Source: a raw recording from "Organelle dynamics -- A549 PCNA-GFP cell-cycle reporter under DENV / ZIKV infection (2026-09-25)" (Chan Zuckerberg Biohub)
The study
Live human lung adenocarcinoma cells (A549) with endogenously tagged PCNA-GFP, a reporter of S-phase DNA replication foci, were left uninfected (well C2) or infected with dengue (C3) or Zika virus (C4) at MOI 5, and filmed in 3D on a combined label-free and light-sheet microscope. 70,000 cells were seeded per well.

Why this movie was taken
It is one of 33 fields of the Zika well, in a collection made to follow organelle and cell-cycle markers during infection; it was not chosen for what it shows. Left panel: PCNA-GFP, white. Right panel: label-free phase of the same field, one plane. 91 frames, 30 min apart, from 3 h to 48 h after infection (virus was added before filming); 0.227 µm per pixel. Fluorescence is a projection that may not span the full cell depth, shown with gamma 0.55 and fixed contrast; the brightest parts can saturate. Bleaching, drift and focus are not corrected. No channel reports which cells are infected. There is one well per condition, and fields of a well can overlap, so they are not independent replicates.

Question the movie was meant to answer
How, if at all, do the PCNA signal, cell-cycle behaviour and cell appearance change over time in a Zika-exposed culture, compared with uninfected and dengue-exposed wells?

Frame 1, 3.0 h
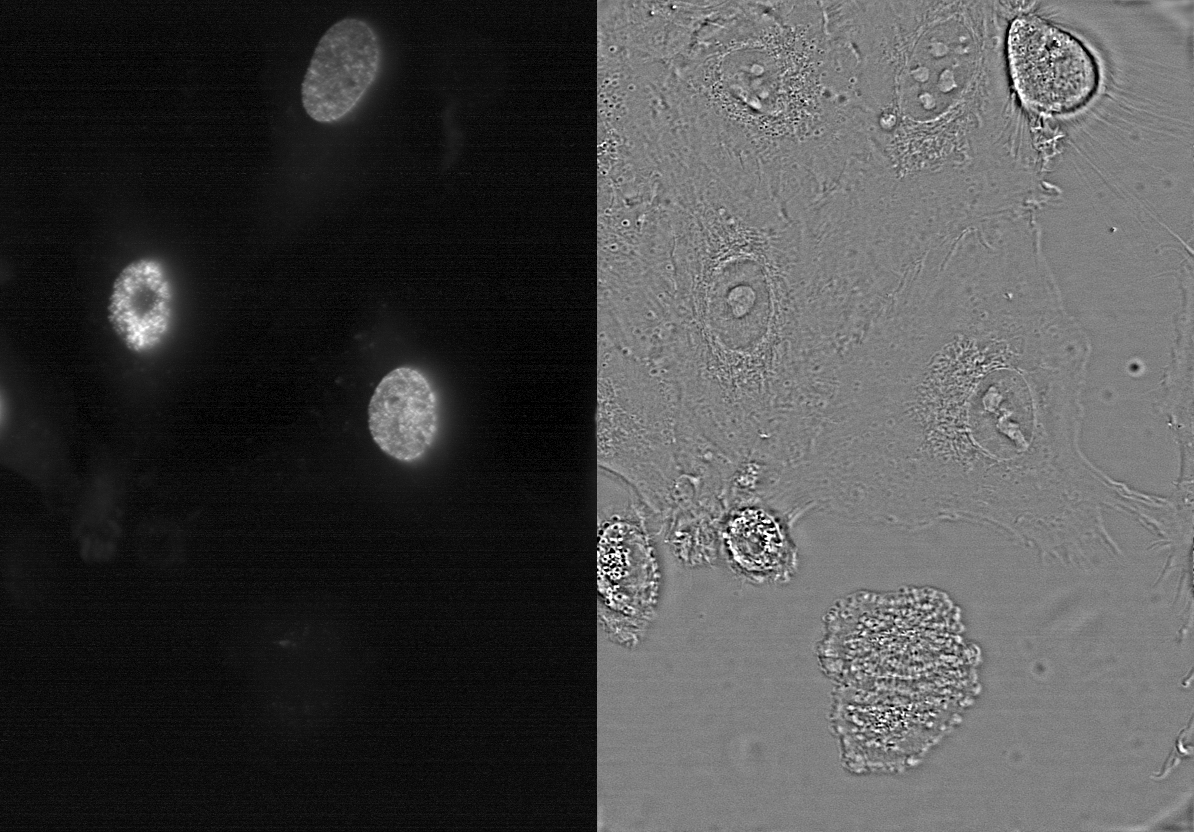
These are A549 lung carcinoma cells carrying tagged PCNA, the sliding clamp that encircles DNA and holds polymerases at replication forks. In S phase, PCNA gathers into foci whose pattern shifts from many fine sites to fewer, larger ones late in S; outside S it is mostly diffuse in the nucleus. Zika virus replicates on remodelled ER membranes in the cytoplasm, so any effect on PCNA would be indirect, through cell-cycle control, stress or death. At 3 h, work on other flavivirus infections suggests entry and early translation, with little new virus yet.

The culture is already a mixture. One spread cell is very probably in S phase: its nucleus is packed with bright PCNA foci around a dark gap that matches its single large nucleolus in phase. Two others have dimmer, finely mottled PCNA, compatible with early S or with a non-replicating phase; one frame cannot decide. A nearby flat cell has a clear nucleus and nucleoli but almost no PCNA signal, so it is probably quiescent or in G1, or expresses little tagged protein.

One PCNA-poor cell is rounded with a taut outline on a spray of retraction fibres, which fits mitotic rounding at least as well as stress. Others are coarsely granular with little PCNA and may be stressed, but so early this could reflect plating or handling rather than Zika.

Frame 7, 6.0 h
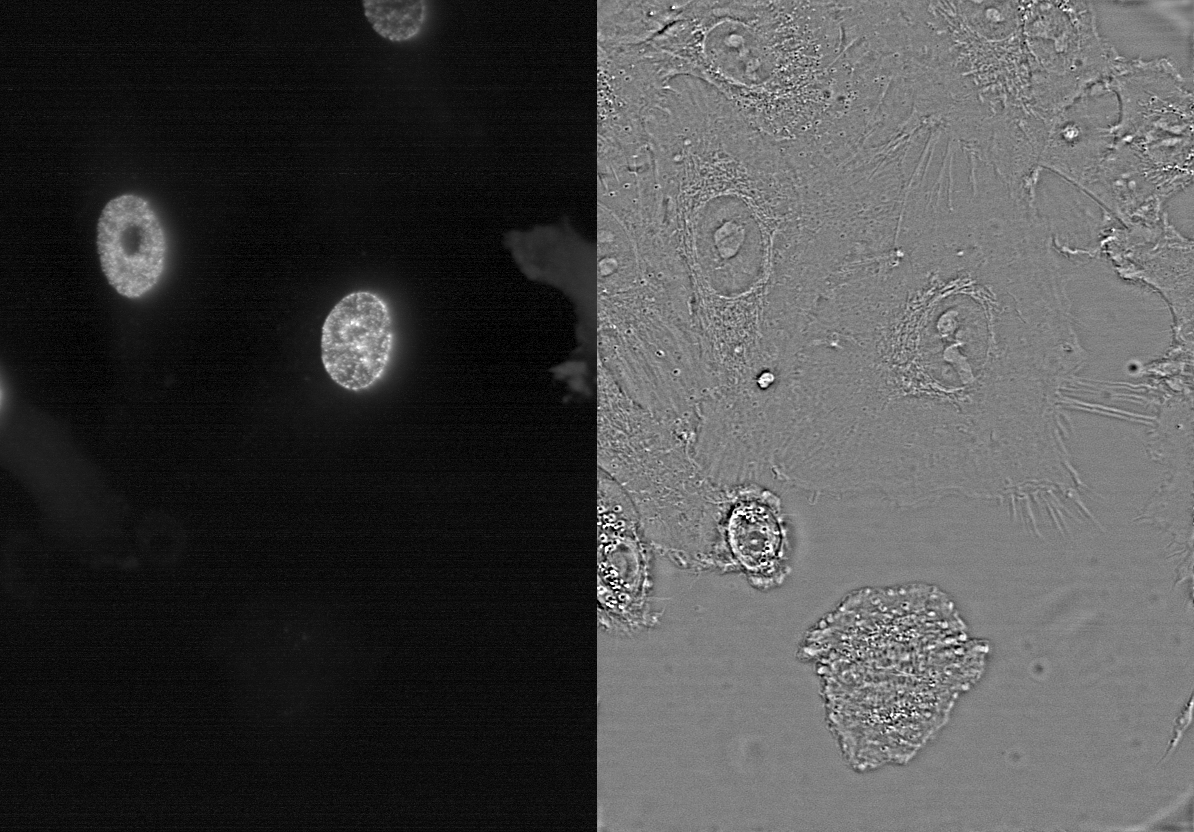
The central cell is replicating its DNA: its mottled PCNA has resolved into sharp foci, first inside the nucleus at about 4 h and then also along the rim by 6 h. This matches the move from early to mid S phase, when forks reach heterochromatin at the nuclear envelope and around nucleoli, and favours early S at 3 h. The third PCNA-positive nucleus, leaving at the top, gains sharp rim foci by 5 h in the same way. The upper-left neighbour's coarse, bright foci have become finer and dimmer while its nucleus enlarged by about a sixth. It is probably still in S, though nuclear flattening, focus or bleaching could contribute, so the dimming does not show S-phase exit.

The rounded PCNA-poor cell has divided: two ragged bodies joined by a strand replace it at 3.5 h, and by 4.5 h they have flattened, with a clear nucleus and nucleoli in the better-seen one. Mitosis therefore completes in this well soon after exposure, in a cell that PCNA barely reports.

Both replicating cells moved the same way while the granular cell stayed put, so this is migration rather than drift. The granular cell still reshapes its edge, so it is probably alive. No Zika-specific block is evident.

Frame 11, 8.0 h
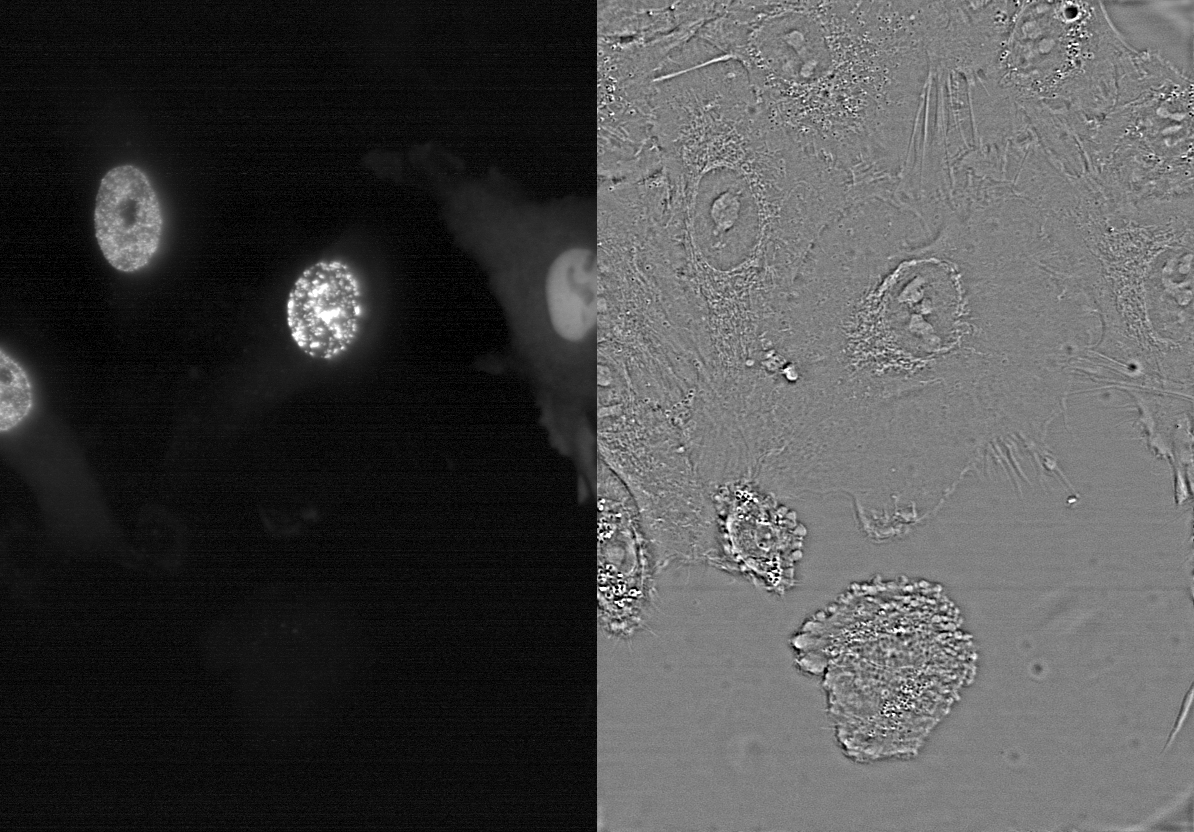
The central cell is moving deeper into S phase, from a mid toward a mid-to-late pattern. Its PCNA foci steadily coarsen and brighten from 6.5 to 8 h, while the space between them darkens. Clusters now lie at the rim and in the interior, where phase shows the nucleoli, as expected when PCNA concentrates at forks in late-replicating heterochromatin. The brightest saturate. Sustained progression argues against a replication block in this cell, whose infection status is unknown.

Its upper-left neighbour stays finely mottled, more than a smooth non-replicating nucleus does, so it is probably still in S. A nucleus entering at the left edge has punctate PCNA and is probably replicating. A new cell has crawled in from the right since 5 h, led by a ragged lamella, and brings a smooth PCNA nucleus with dark nucleolar gaps and marked cytoplasmic signal. It is not one of the daughters of the 3.5 h division, which are PCNA-poor and spread elsewhere. It is probably not replicating; G1 and G2 both fit.

The large granular cell keeps its beaded edge and pushes blebs from opposite sides, as it has intermittently since 3.5 h, and the smaller one becomes knobbly by 8 h. This could mean stress or active cortical contraction; neither has visibly died.

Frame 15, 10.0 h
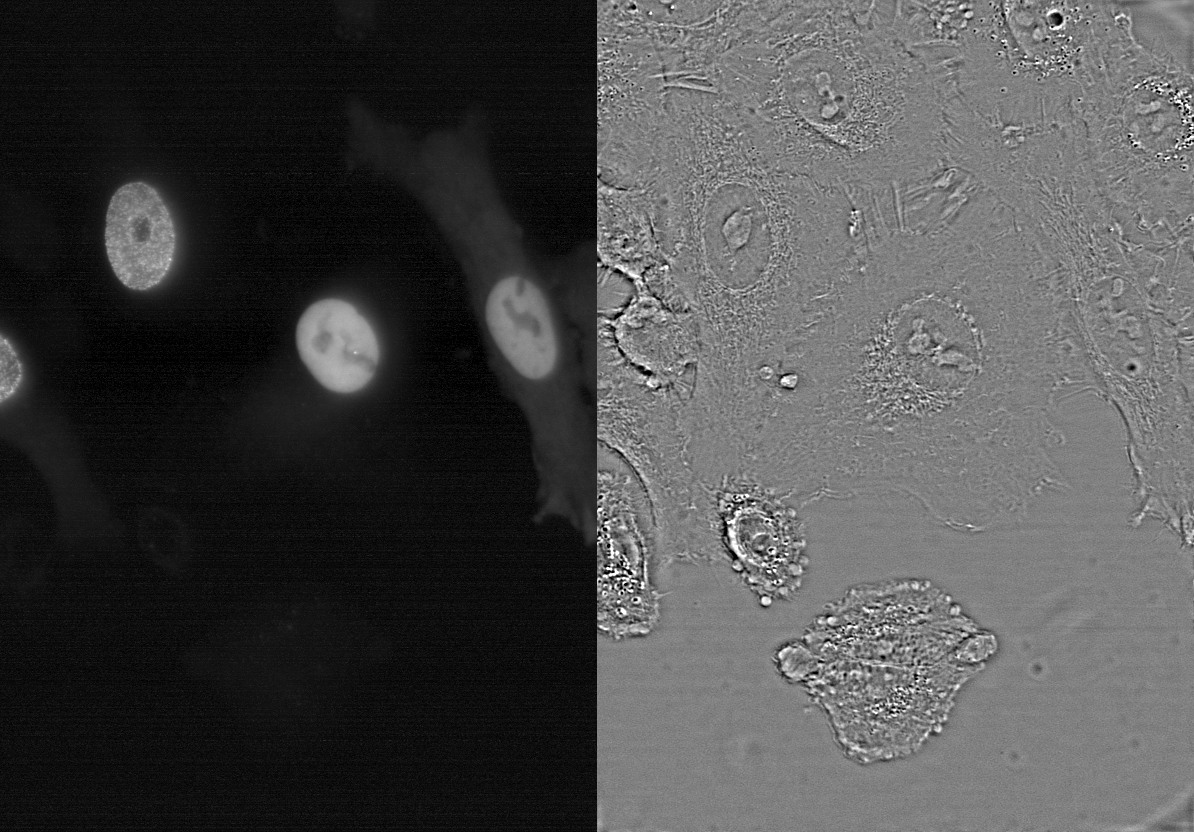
The central cell has finished almost all of its DNA replication and is passing from late S into G2. At 8.5 h its PCNA was still in large, separate foci on a dark nucleoplasm. By 9 h nearly all had dispersed, leaving an evenly bright nucleus with a few pinpoints, and by 10 h about one remains beside a nucleolus. Clamps unloaded as the last forks terminate would rejoin the diffuse pool: focal contrast falls fourfold in this half hour while summed nuclear PCNA falls by only about a fifth, so PCNA is mostly redistributed rather than lost. The lingering spots probably mark the last heterochromatin to replicate, or repair. An abrupt replication arrest fits less well after such an orderly progression. This cell completed S phase in a Zika-exposed well, but its infection status is unknown.

The upper-left neighbour shows finer speckling with small foci at its rim by 10 h, making ongoing S phase more plausible. The right-hand cell migrates inward with smooth PCNA, so it remains non-replicating, in G1 or G2.

The large granular cell pushes out big blebs at opposite sides, suggesting strong cortical contraction or stress, but it stays attached.

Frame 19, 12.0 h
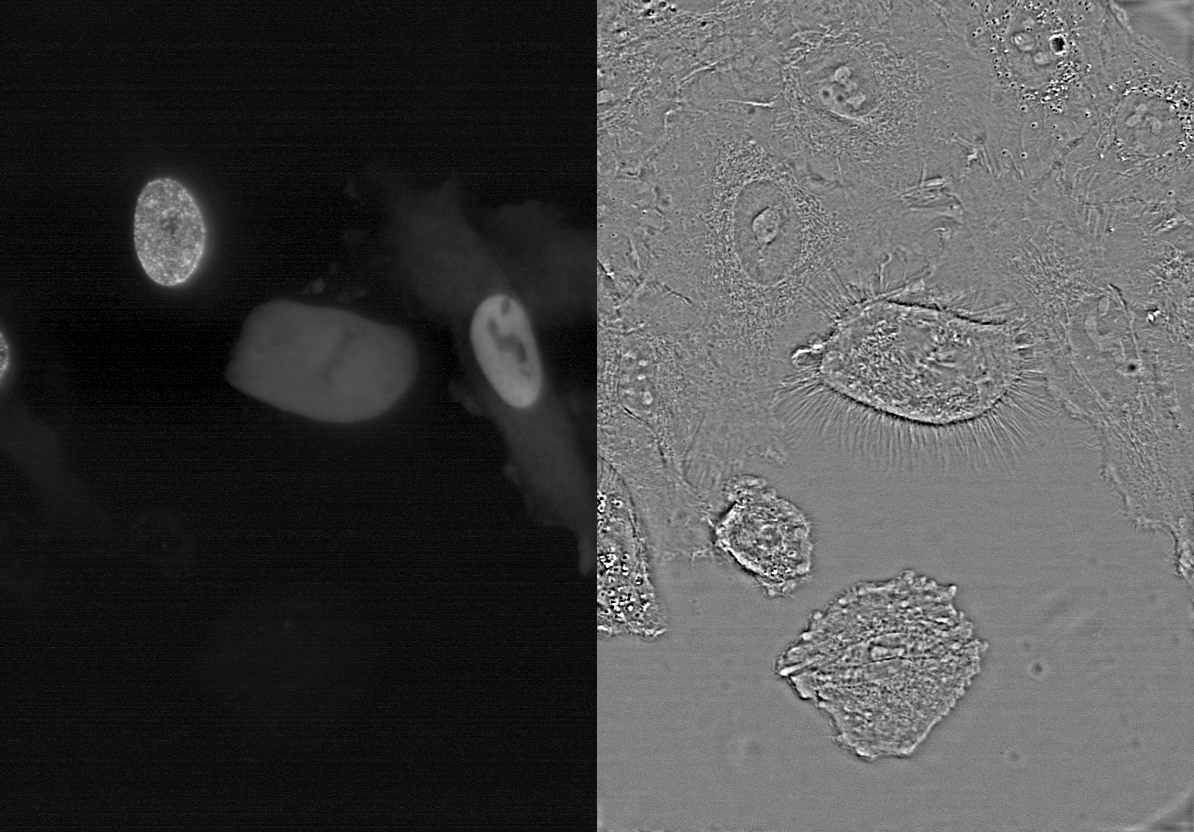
The central cell has entered mitosis, completing the S-to-M sequence followed since 3 h. Its last replication focus is gone by 10.5 h, and its nucleus stays smooth until 11.5 h, when it becomes indented, possibly as prophase microtubules pull on the envelope. By 12 h the envelope has broken down. PCNA floods the contracted cell and is excluded from an oblique dark band, probably chromosomes gathering at the metaphase plate. Dilution into a larger volume explains part of the dimming; the summed signal also drops by about two fifths, probably because the rounded cell is thicker than the imaged depth. The retracting margin leaves a fringe of retraction fibres, typical adhesive anchors of mitotic rounding. Mitosis comes about 3 h after bulk replication ended and within 1.5 h of the last focus, close to the two hours or so measured from last focus to envelope breakdown in HeLa cells (PMC3447815). This argues against a G2 arrest in this cell, whose infection status is unknown.

The upper-left neighbour develops sharp foci throughout its nucleus and rim from 10.5 h, so it is now convincingly in S phase. The right-hand nucleus stays smooth. The large granular cell withdraws its big blebs by 11 h, favouring reversible cortical contraction over imminent death.

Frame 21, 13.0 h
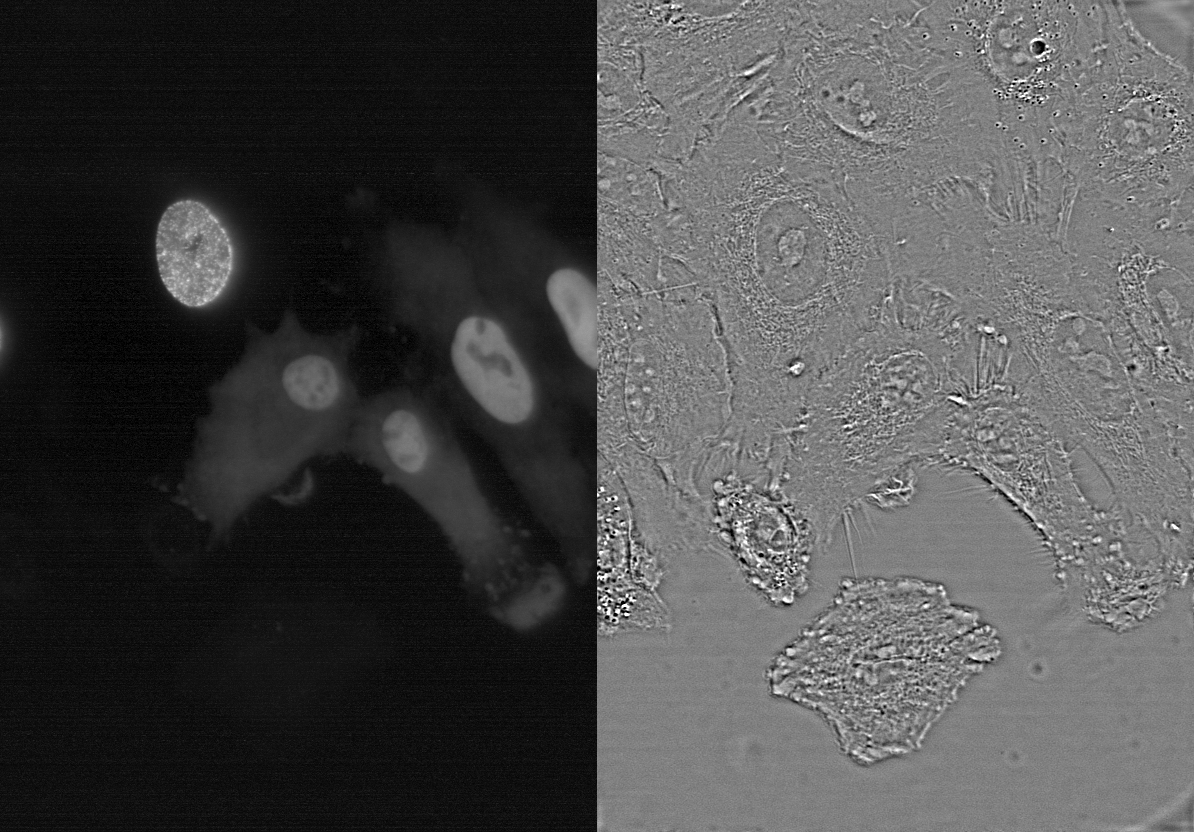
The central cell has completed mitosis, and its two daughters are entering G1. They have already separated into ragged, spreading bodies by 12.5 h, on either side of the former dark band, which supports the metaphase-plate reading. PCNA is then still spread through each body with no distinct nucleus. By 13 h each daughter has a small, round-to-oval nucleus enriched in smooth PCNA with dark gaps, probably re-forming nucleoli. The rebuilt envelopes are therefore importing PCNA again, though much remains in the cytoplasm. Both daughters re-spread within an hour, one sending a long process into the open space. Division therefore succeeded in this Zika-exposed well, without showing whether this cell was infected.

The right-hand cell shares the daughters' smooth nucleus and cytoplasmic PCNA, which modestly favours G1. A similar smooth nucleus enters behind it from 12.5 h, possibly its sister. The upper-left neighbour is still replicating, with foci throughout its nucleus and rim. The large granular cell keeps remodelling its edge, so it remains alive.

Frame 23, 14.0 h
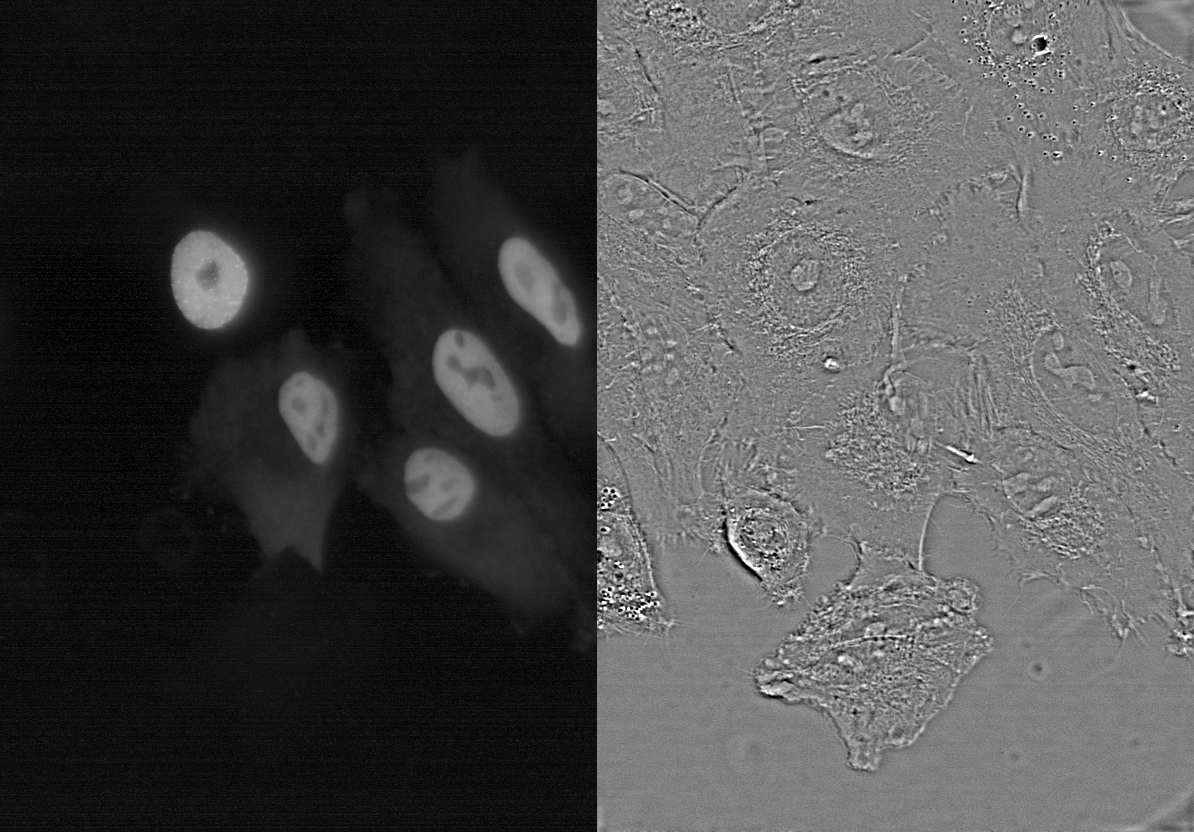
The upper-left neighbour has abruptly released most of its PCNA from replication foci. Its nucleus is crowded with foci at 13 h, but by 13.5 h PCNA is almost even, with small specks mainly near the rim, and it remains so at 14 h. The strong diffuse signal suggests clamp unloading rather than PCNA loss. Completion of S phase and entry into G2 is plausible, but this cell never clearly showed the large late-S foci seen in the central cell. Replication arrest therefore remains possible, and a focal change could contribute. Renewed foci would argue against G2, while mitosis would support it.

The two daughters continue into G1: their nuclei enlarge, cytoplasmic PCNA dims and dark nucleolar gaps become broader and clearer. This fits continued nuclear import, dilution by cell spreading and nucleolar reassembly. The right daughter broadens along its former process, while the left daughter makes contact with the large granular cell, which extends its edge to meet it. The smaller granular cell loses its knobbly margin and flattens, again favouring reversible cortical activity over imminent death.

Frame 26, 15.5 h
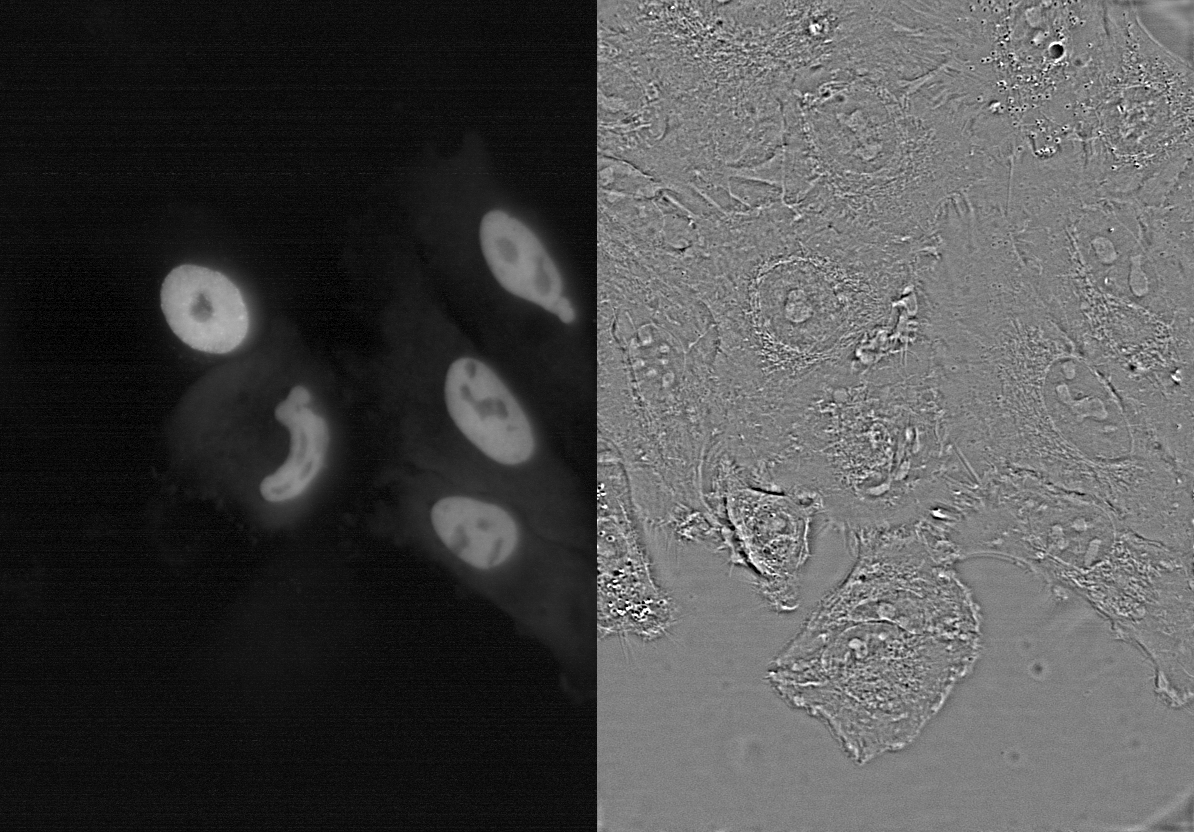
The left daughter's nucleus is being bent by forces in its cytoplasm. It goes from oval at 14 h to notched at 14.5 h, lobed at 15 h and a deep crescent with an end bud by 15.5 h. The hollow faces a granular organelle mass in phase, while smooth nuclear PCNA and nucleolar gaps persist, so the envelope probably remains largely intact. Elsewhere, Zika infection gathers actin, tubulin and vimentin beside the nucleus, sometimes as a cage (PMC10766649), which could indent it. However, a centrosome–Golgi cluster or uneven traction could also do this, especially as the daughter withdraws its lower process at the same time. Its sister's nucleus only broadens, and infection status is unknown for both.

The nucleus at the right draws out a small PCNA-filled bud at its tip, suggesting a local envelope herniation.

The upper-left neighbour keeps even PCNA with only a few rim specks, strengthening G2 without proving it. The large granular body smooths and flattens as it spreads upward, remaining viable. As it thins, phase shows two groups of nucleoli on either side of a bright seam, so it is either binucleate or, more likely given the seam, two tightly apposed cells.

